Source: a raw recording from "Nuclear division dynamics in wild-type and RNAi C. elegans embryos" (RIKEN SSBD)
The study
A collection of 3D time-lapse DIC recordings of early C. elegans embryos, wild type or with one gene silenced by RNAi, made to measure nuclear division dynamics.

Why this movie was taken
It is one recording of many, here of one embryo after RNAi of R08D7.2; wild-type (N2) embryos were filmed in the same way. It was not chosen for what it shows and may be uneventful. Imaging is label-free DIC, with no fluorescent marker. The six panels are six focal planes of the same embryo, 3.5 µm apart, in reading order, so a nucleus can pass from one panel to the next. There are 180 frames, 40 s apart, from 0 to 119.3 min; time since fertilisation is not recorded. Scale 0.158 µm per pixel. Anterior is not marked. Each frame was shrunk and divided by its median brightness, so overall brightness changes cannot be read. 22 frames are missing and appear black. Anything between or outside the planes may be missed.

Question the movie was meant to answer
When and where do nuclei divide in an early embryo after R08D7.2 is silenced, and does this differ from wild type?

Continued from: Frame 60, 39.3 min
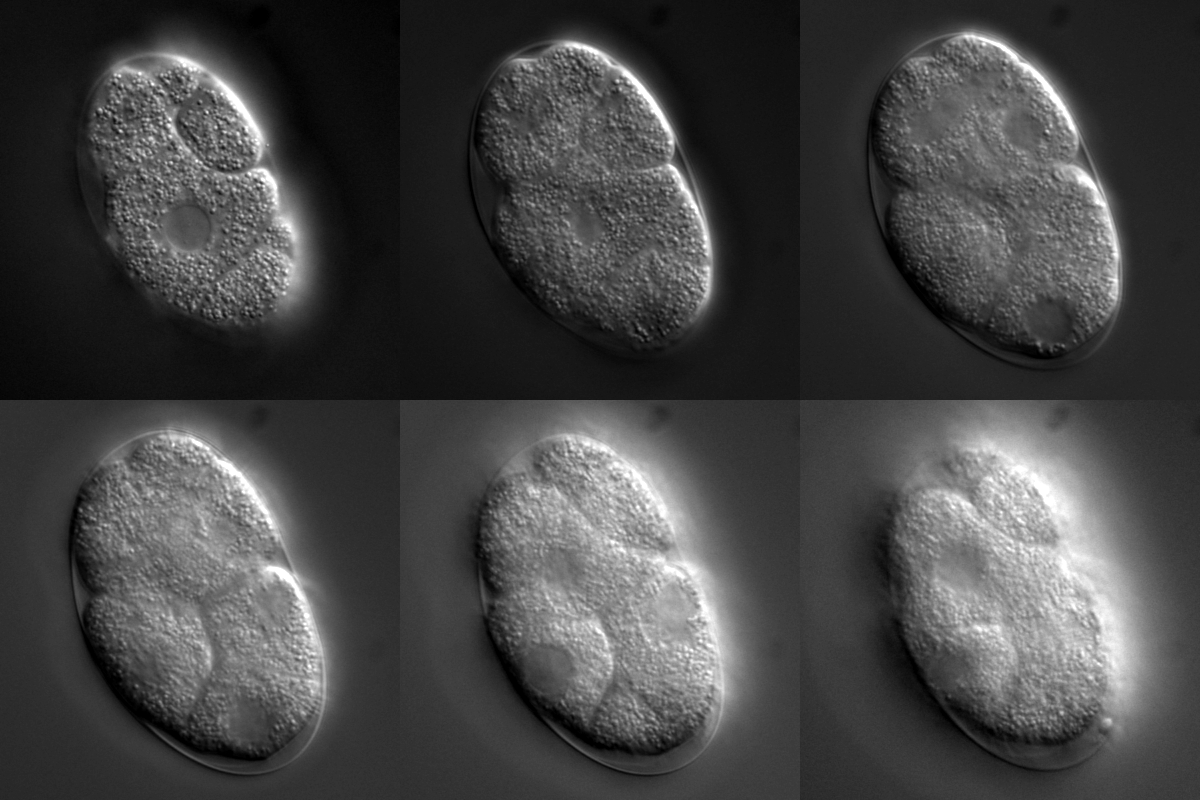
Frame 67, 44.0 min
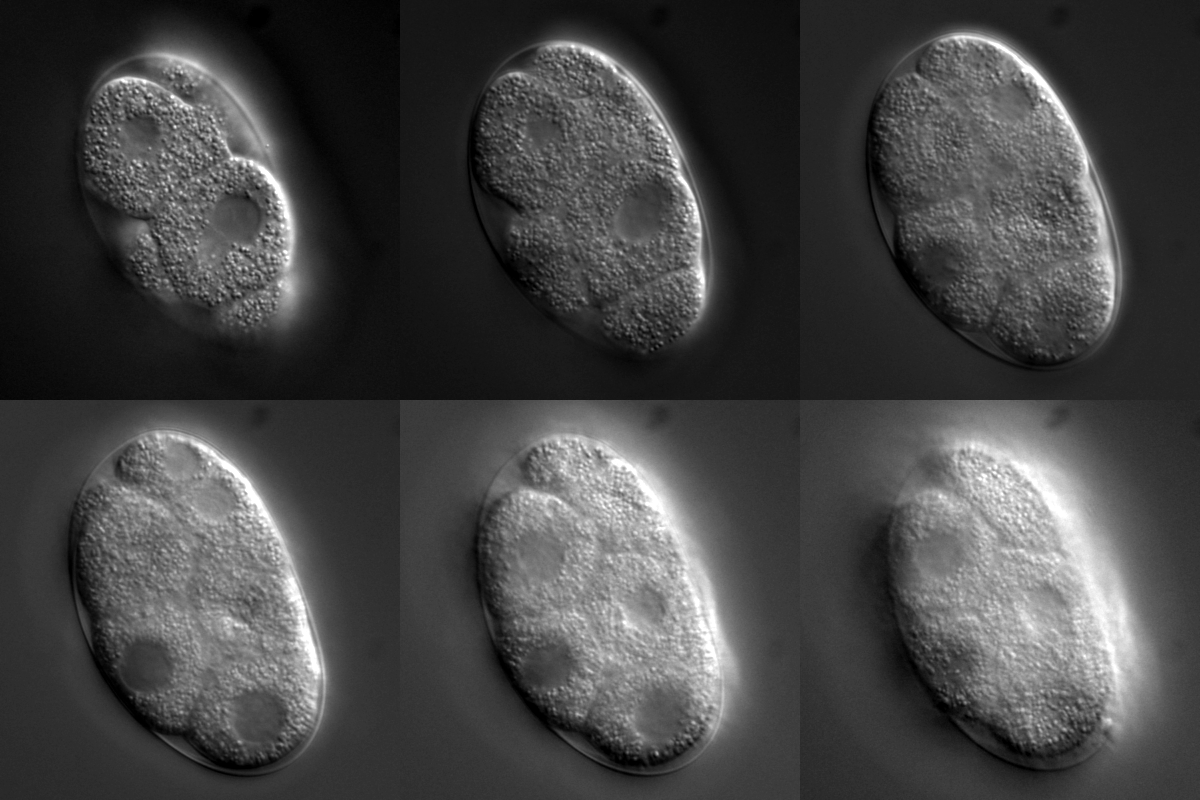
P2 finishes dividing into C and P3, completing the eight-cell stage, and the embryo then rolls about its long axis while its cells stay in interphase or early prophase. P2's dorsal notch is deep at 40.0 min, and by 40.7 min a cleft separates a larger dorsal cell, C, from a small cell at the posterior tip, P3. P2's cytokinesis therefore trails EMS's by only 3–4 min. The unequal sizes fit continued polarity in the germline lineage, whose small daughter is P3. Nuclei re-form in C by about 42 min and in P3 by about 43 min.

ABpl's nucleus moves toward the ventral flank. C's nucleus rises from the second plane to the first, ABar's rises from the fifth to the fourth, and MS's sinks, so the dorsal side turns toward the shallowest plane. This shared movement fits rotation better than independent crawling. In wild type, compressed embryos often turn this way.

Eight nuclei can be placed at 44.0 min: four AB granddaughters, MS, E, C and P3. None has broken down. Several enlarge, and a granule-poor patch beside ABpl's nucleus may be a centrosome region, hinting at preparation for the next AB division.

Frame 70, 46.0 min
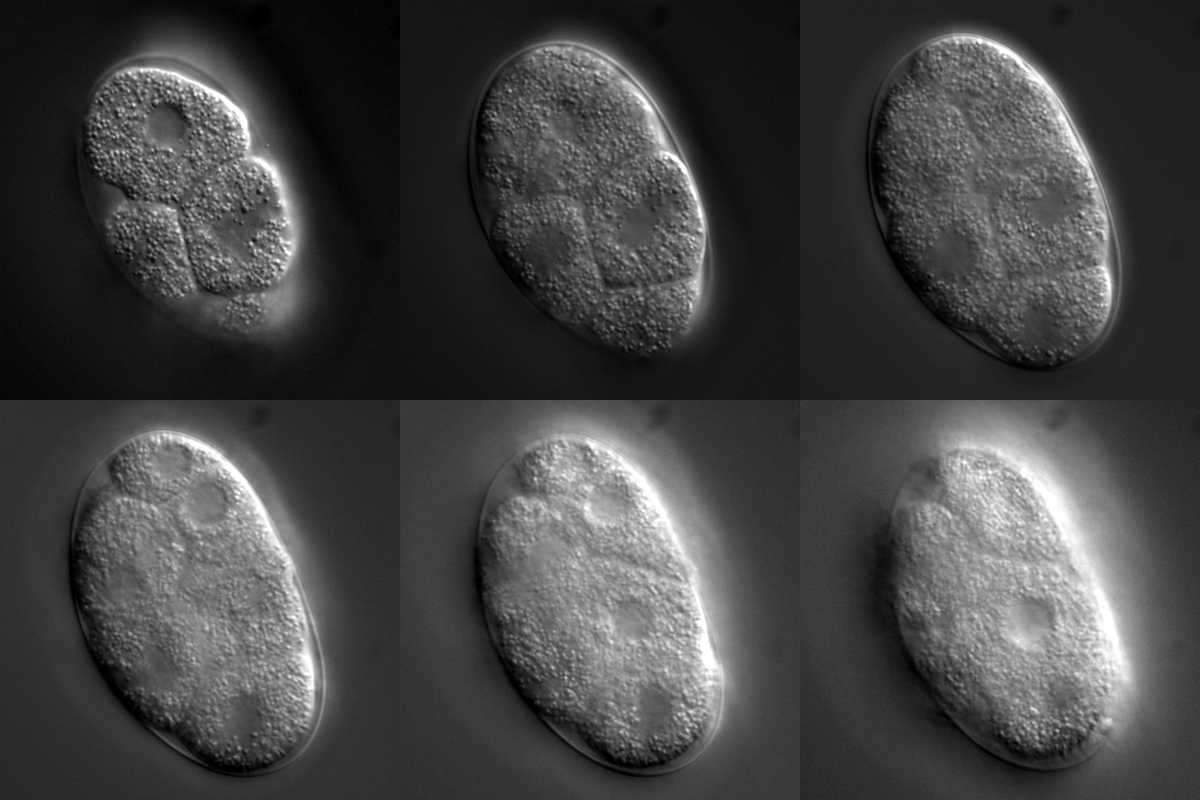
The four AB granddaughters start the next round of mitosis, ahead of E, MS, C and P3, while the embryo keeps rolling about its long axis. ABpl's nucleus is round and crisp at 44.0 min; by 46.0 min its clear area is irregular and dotted with granules, so its envelope is probably breaking down. The granule-poor patch beside it widens, consistent with a centrosome and growing aster. ABpr's nucleus, deep on the dorsal flank, fades over the same minutes, leaving only a faint clear area in the middle planes. ABal's, at the anterior end, shrinks and loses sharpness, while ABar's is still round. Sinking could blur some outlines, but the changes fall in one lineage.

C, E, P3 and MS keep crisp nuclei. Leading AB cells with lagging posterior lineages resemble wild type, where these founder cells run at different speeds.

The roll continues in the same direction: ABar's nucleus rises from the fourth plane to the third, C's, shallow on the dorsal posterior surface, drifts toward the ventral flank, and ABpl's and MS's sink.

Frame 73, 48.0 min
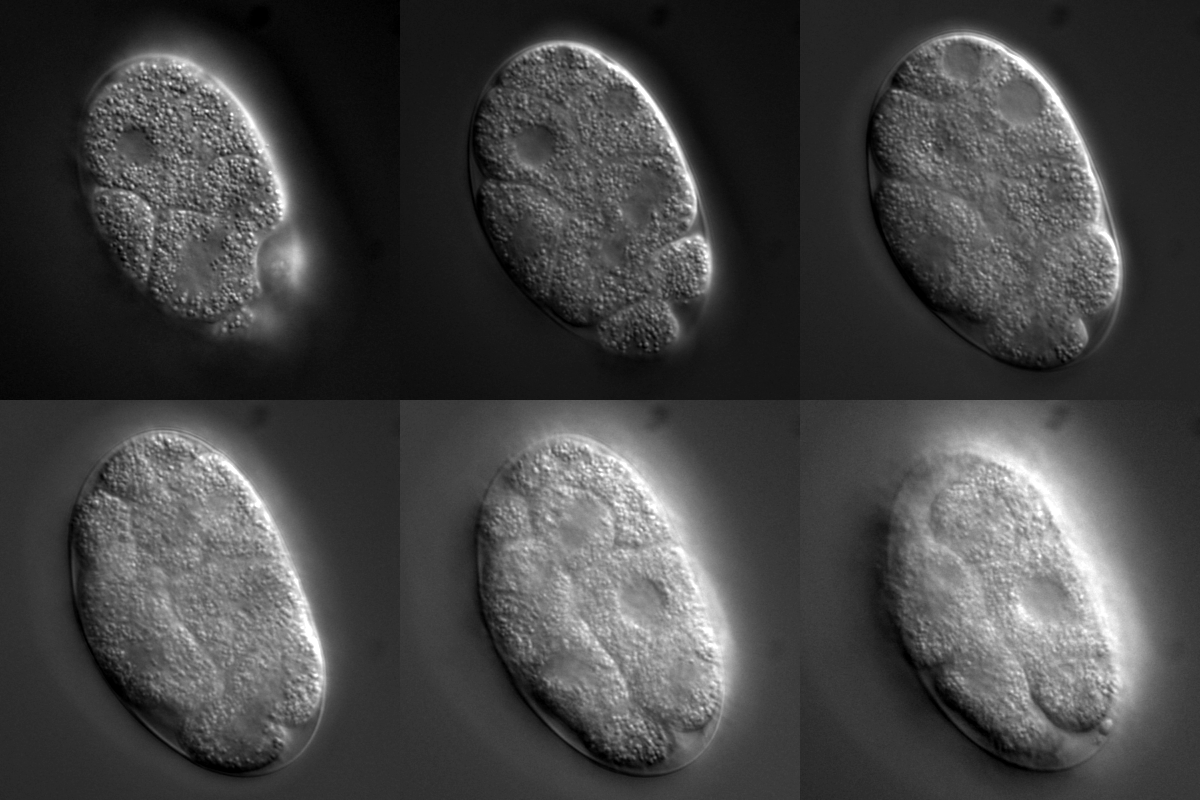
The AB granddaughters divide together while C, E, P3 and MS remain in interphase. ABal's cytokinesis is clearest: its clear area becomes irregular by 46.7 min, and by 48.0 min a new notch splits the anterior end into a flank lobe and a tip lobe in planes two to five. ABpl's nucleus has gone, and separate granule-poor areas lie in its first two planes, probably spindle or separated chromosome regions, though its furrow is unclear. ABar's nucleus, still round at 46.0 min, has been lost too, and small clear areas deep on the dorsal flank may be nuclei re-forming in ABpr's daughters. This wave comes about 16 min after the AB daughters divided.

The nuclei of the four non-AB cells stay crisp: C's shallow at the dorsal posterior, P3's and E's side by side near the posterior end, and MS's large and deep on the ventral side. Their persistence through an AB mitosis shows that the lineages keep separate clocks, as in wild type.

The roll appears to reverse. C's nucleus moves back toward the dorsal flank, E's and P3's rise from the fourth plane to the third, and MS's rises. Mitotic rounding and unequal cell pushing probably contribute.

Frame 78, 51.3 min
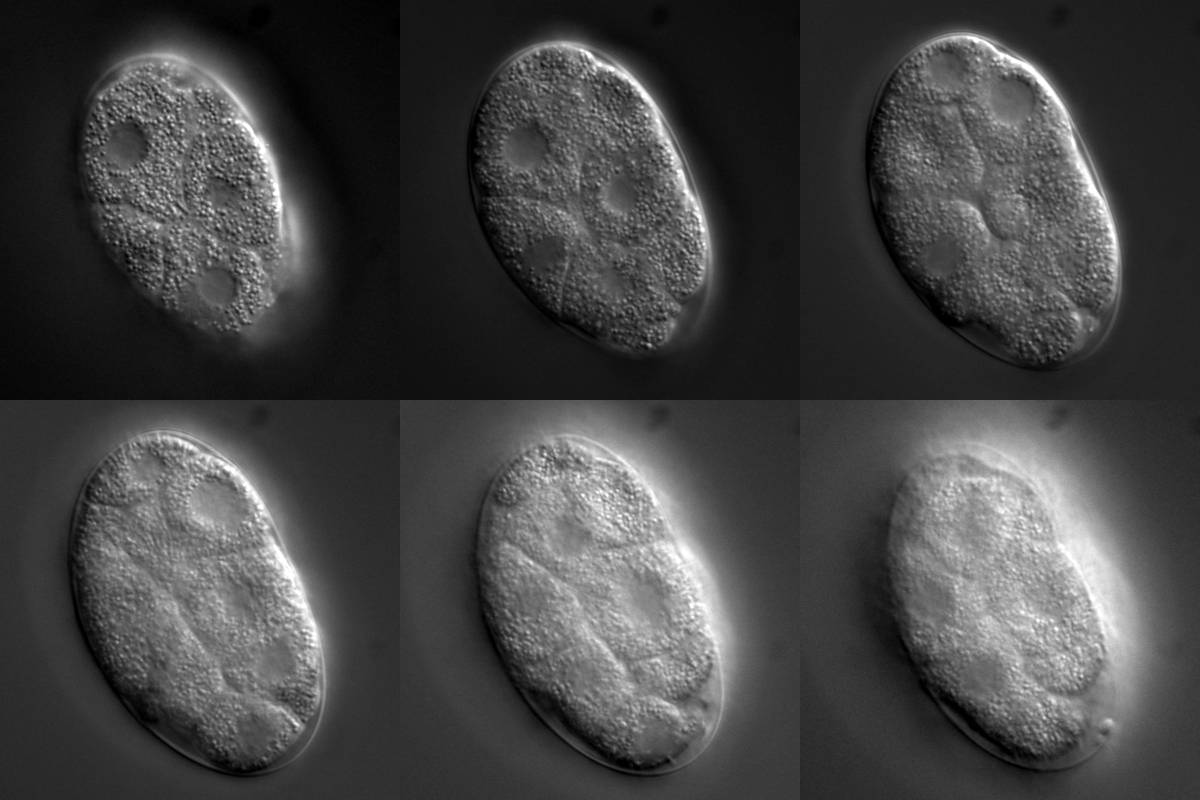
The embryo reaches about the 12-cell stage: nuclei re-form in the new AB cells, which flatten back together, while MS prepares to divide. The two granule-poor areas in ABpl become round nuclei, the more posterior by about 49–50 min and the anterior one by 50–51 min, with a boundary between them. Clear nuclei also sharpen along the dorsal and deep flanks. The flank and tip lobes at the anterior end, the ABal daughters, each gain a nucleus, and the notch between them largely closes, consistent with relaxing cortical tension and renewed adhesion.

About a dozen nuclei can be followed, fitting eight AB cells plus MS, E, C and P3, as in wild type.

The four non-AB nuclei have not divided and have grown. E's and C's are large and crisp. MS's, deep on the ventral side, is sharp at 50.0 min but less distinct at 51.3 min and fades from the deepest plane, so MS may be approaching mitosis first, though movement in depth could contribute.

A smooth central pocket between rounded cell faces may be an early blastocoel gap.

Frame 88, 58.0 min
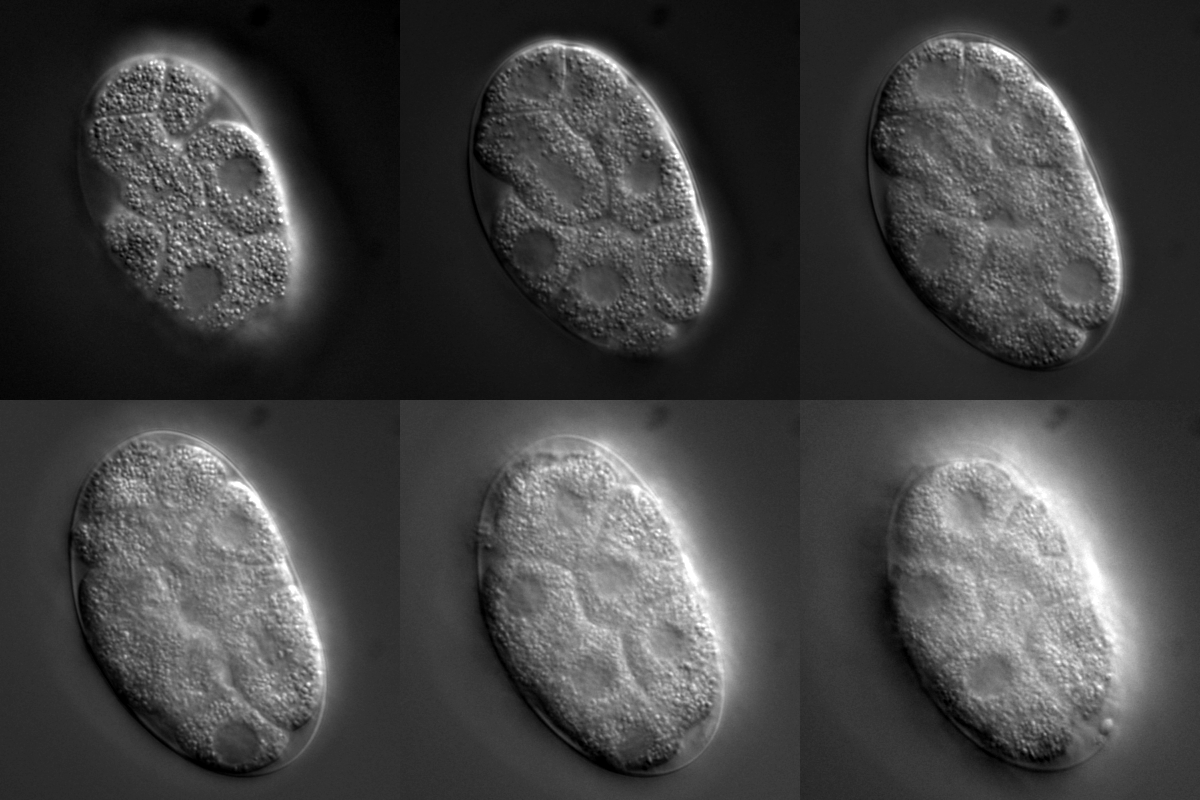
MS and then E divide while the AB cells rest in interphase, and C enters mitosis next. MS's nucleus is gone by 52–53 min, when the cell is elongated along the ventral side; it cleaves around 54 min. E's large nucleus blurs at 53–54 min and a furrow cuts its ventral surface at 55.3 min. Rounding of these two cells opens the ventral notch between them, which shallows as the daughters settle. Small nuclei re-form in both pairs by about 57 min.

C, a large dorsal posterior cell, is round at 56.0–56.7 min with a shrinking nucleus. By 58.0 min it is stretched obliquely, its clear area is elongated and a gap opens beneath the eggshell beside it, so it is probably in anaphase.

Counted from their births, MS took about 17 min and E about 18–19 min, longer than the 16 min of the AB cells. P3's nucleus stays intact. MS, E, C, with P3 later, matches the wild-type order, as expected if polarity and P2 signalling set lineage clocks.

Several nuclei change depth through a small roll or repacking. The central pocket narrows in the third plane but persists just beneath it, so it may still be a blastocoel gap.

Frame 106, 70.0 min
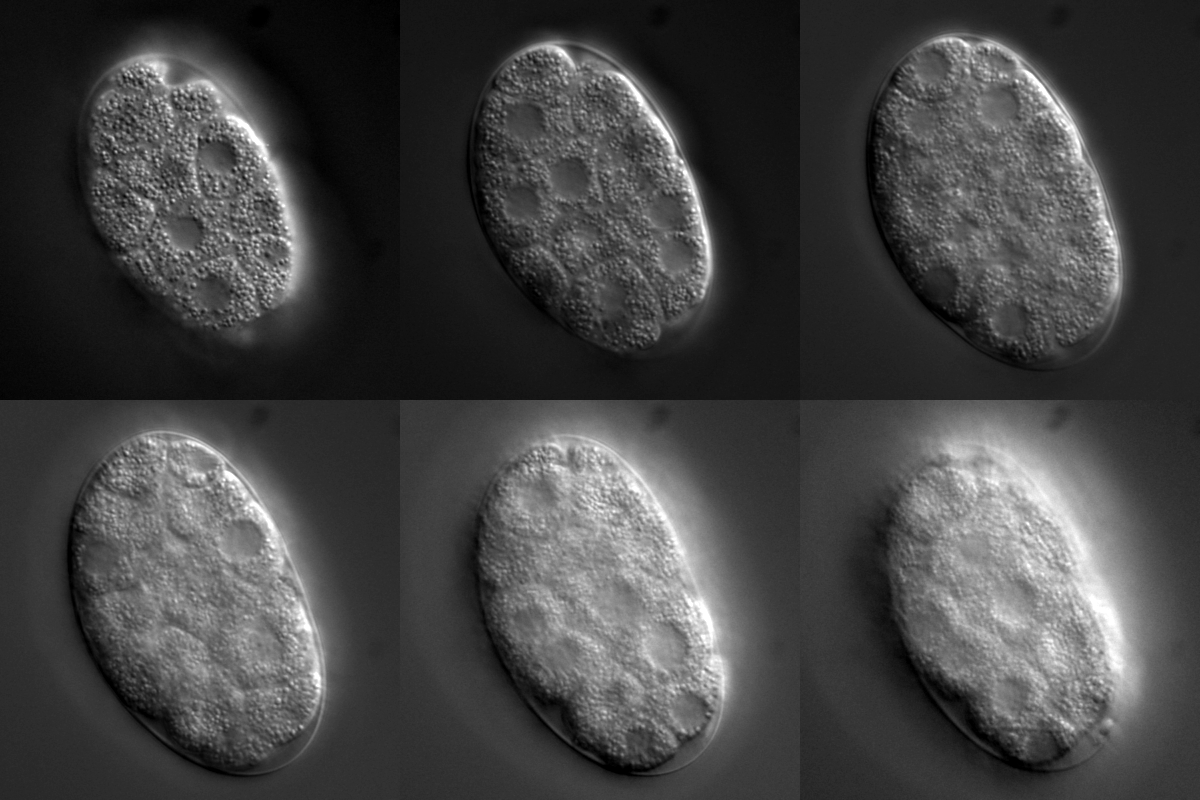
The embryo passes through another staggered round of mitosis and is back in interphase with about 24 cells. C divides first: its furrow cuts in at 58.7 min and two nuclei are present by about 61 min. C took about 19 min from its birth, longer than the AB, MS or E cycles.

The eight AB cells follow. Surface and flank nuclei become poorly bounded from about 62 min, deep ones fade by 64 min, and an anterior surface cell is elongated with irregular granule-poor regions. Small nuclei re-form by 66 min and are crisp by 70 min. AB divisions near 32, 48 and 64 min give a steady cycle of about 16 min.

P3, at the posterior tip, divides at about the same time. Its nucleus swells, becomes an elongated clear band by 64.0 min, and a notch splits the tip at 64.7 min, giving P4 and D about 25 min after P3's birth.

The E and MS daughters keep round nuclei throughout. Sixteen AB cells plus two each from MS, E and C, with D and P4, make 24, the wild-type number, though I cannot trace every AB cell.

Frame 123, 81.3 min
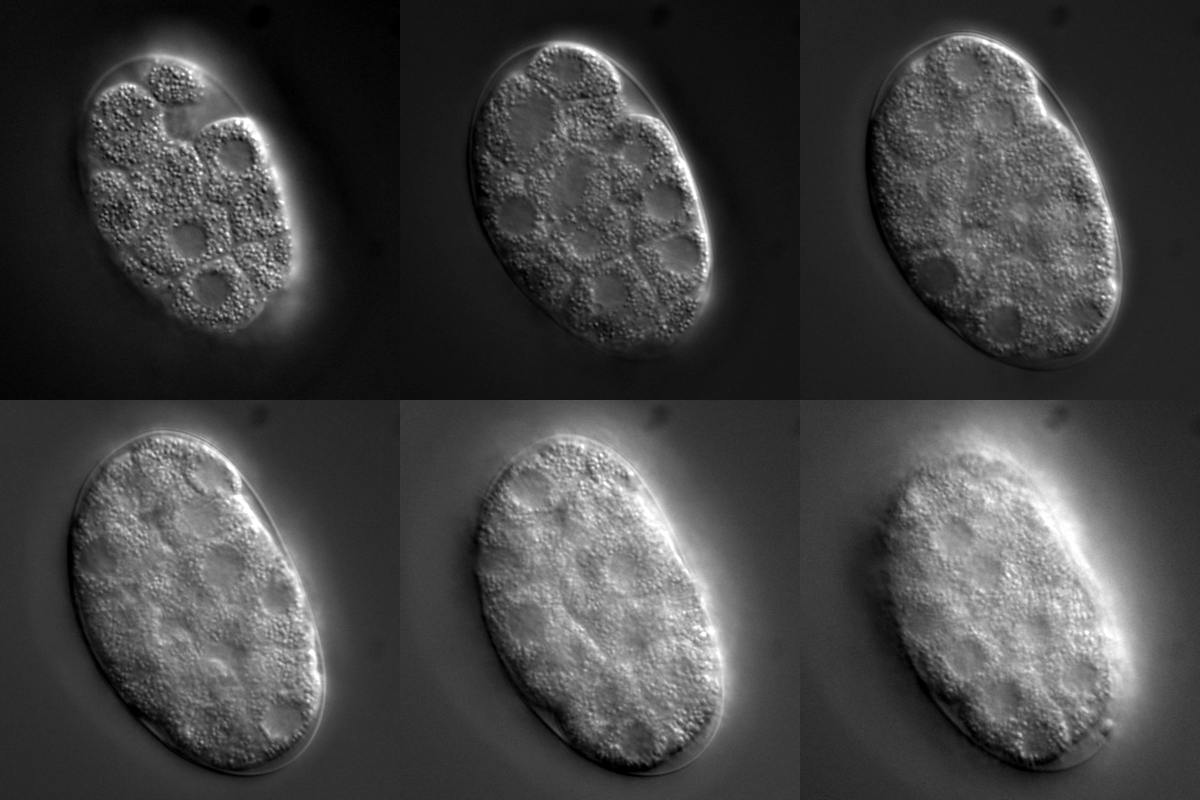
The AB cells spend this interval in interphase while the MS daughters divide, the C daughters enter mitosis and the E daughters begin to sink inward. On the ventral flank an MS daughter rounds up and bulges by 72 min. Its nucleus elongates at 74.0 min, its sister's is lost by 74.7 min, and a notch splits the bulge at 76 min. The MS daughters' cycle of about 22 min matches the wild-type 22–24 min [PMC4152275].

The two E daughters, Ea and Ep, keep large crisp nuclei in the third and fourth planes. Between 70 and 81 min these move from roughly 8–9 µm to about 11 µm from the embryo's outline. In wild type Ea and Ep are the first cells to ingress, at the 26-cell stage [PMC4152275], so this is probably gastrulation starting, although actomyosin is not visible here.

Two dorsal posterior surface nuclei, at the positions of C's daughters, swell and lose their edges by 80–81 min. AB nuclei remain crisp about 17 min after their last wave, so that cycle is lengthening, as in wild type.

A posterior cleft deepens, leaving one tip cell, probably D, almost isolated in the shallowest plane.

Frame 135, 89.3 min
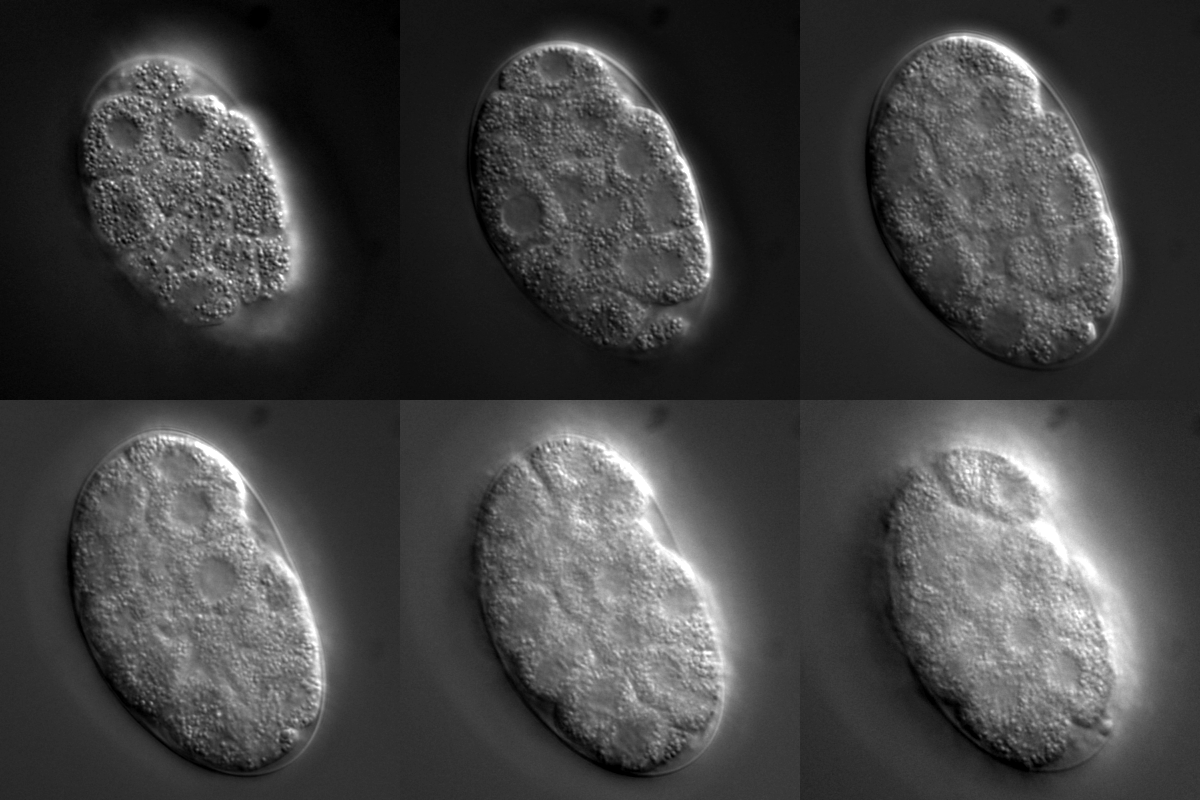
The C daughters finish mitosis, anterior surface AB cells enter it, and the E daughters sink deeper. Where two dorsal posterior nuclei had swollen and blurred at 81.3 min, two smaller pairs are present by about 84–86 min and crisp by 89.3 min. C's daughters thus divided near 82–83 min, about 24 min after C.

An anterior surface nucleus loses its sharp edge by 86.6 min and its round outline by 88.0 min, and neighbours fade by 89.3 min, with new notches between anterior cells. Envelope breakdown and mitotic rounding are likely. About 24 min since the 64 min wave confirms that the AB cycle has lengthened, as in wild type.

Ea and Ep keep intact nuclei through this wave and by 90 min lie about 12–14 µm from the embryo's outline, so ingression probably continues. Their long interphase is a hallmark of the wild-type gut lineage.

The shallow posterior cleft fills, while a deep posterior cell bulges out with an elongated, streaky granule-poor region, possibly a spindle. Local mitotic tension and repacking around the sinking cells explain these gaps better than lasting adhesion loss.

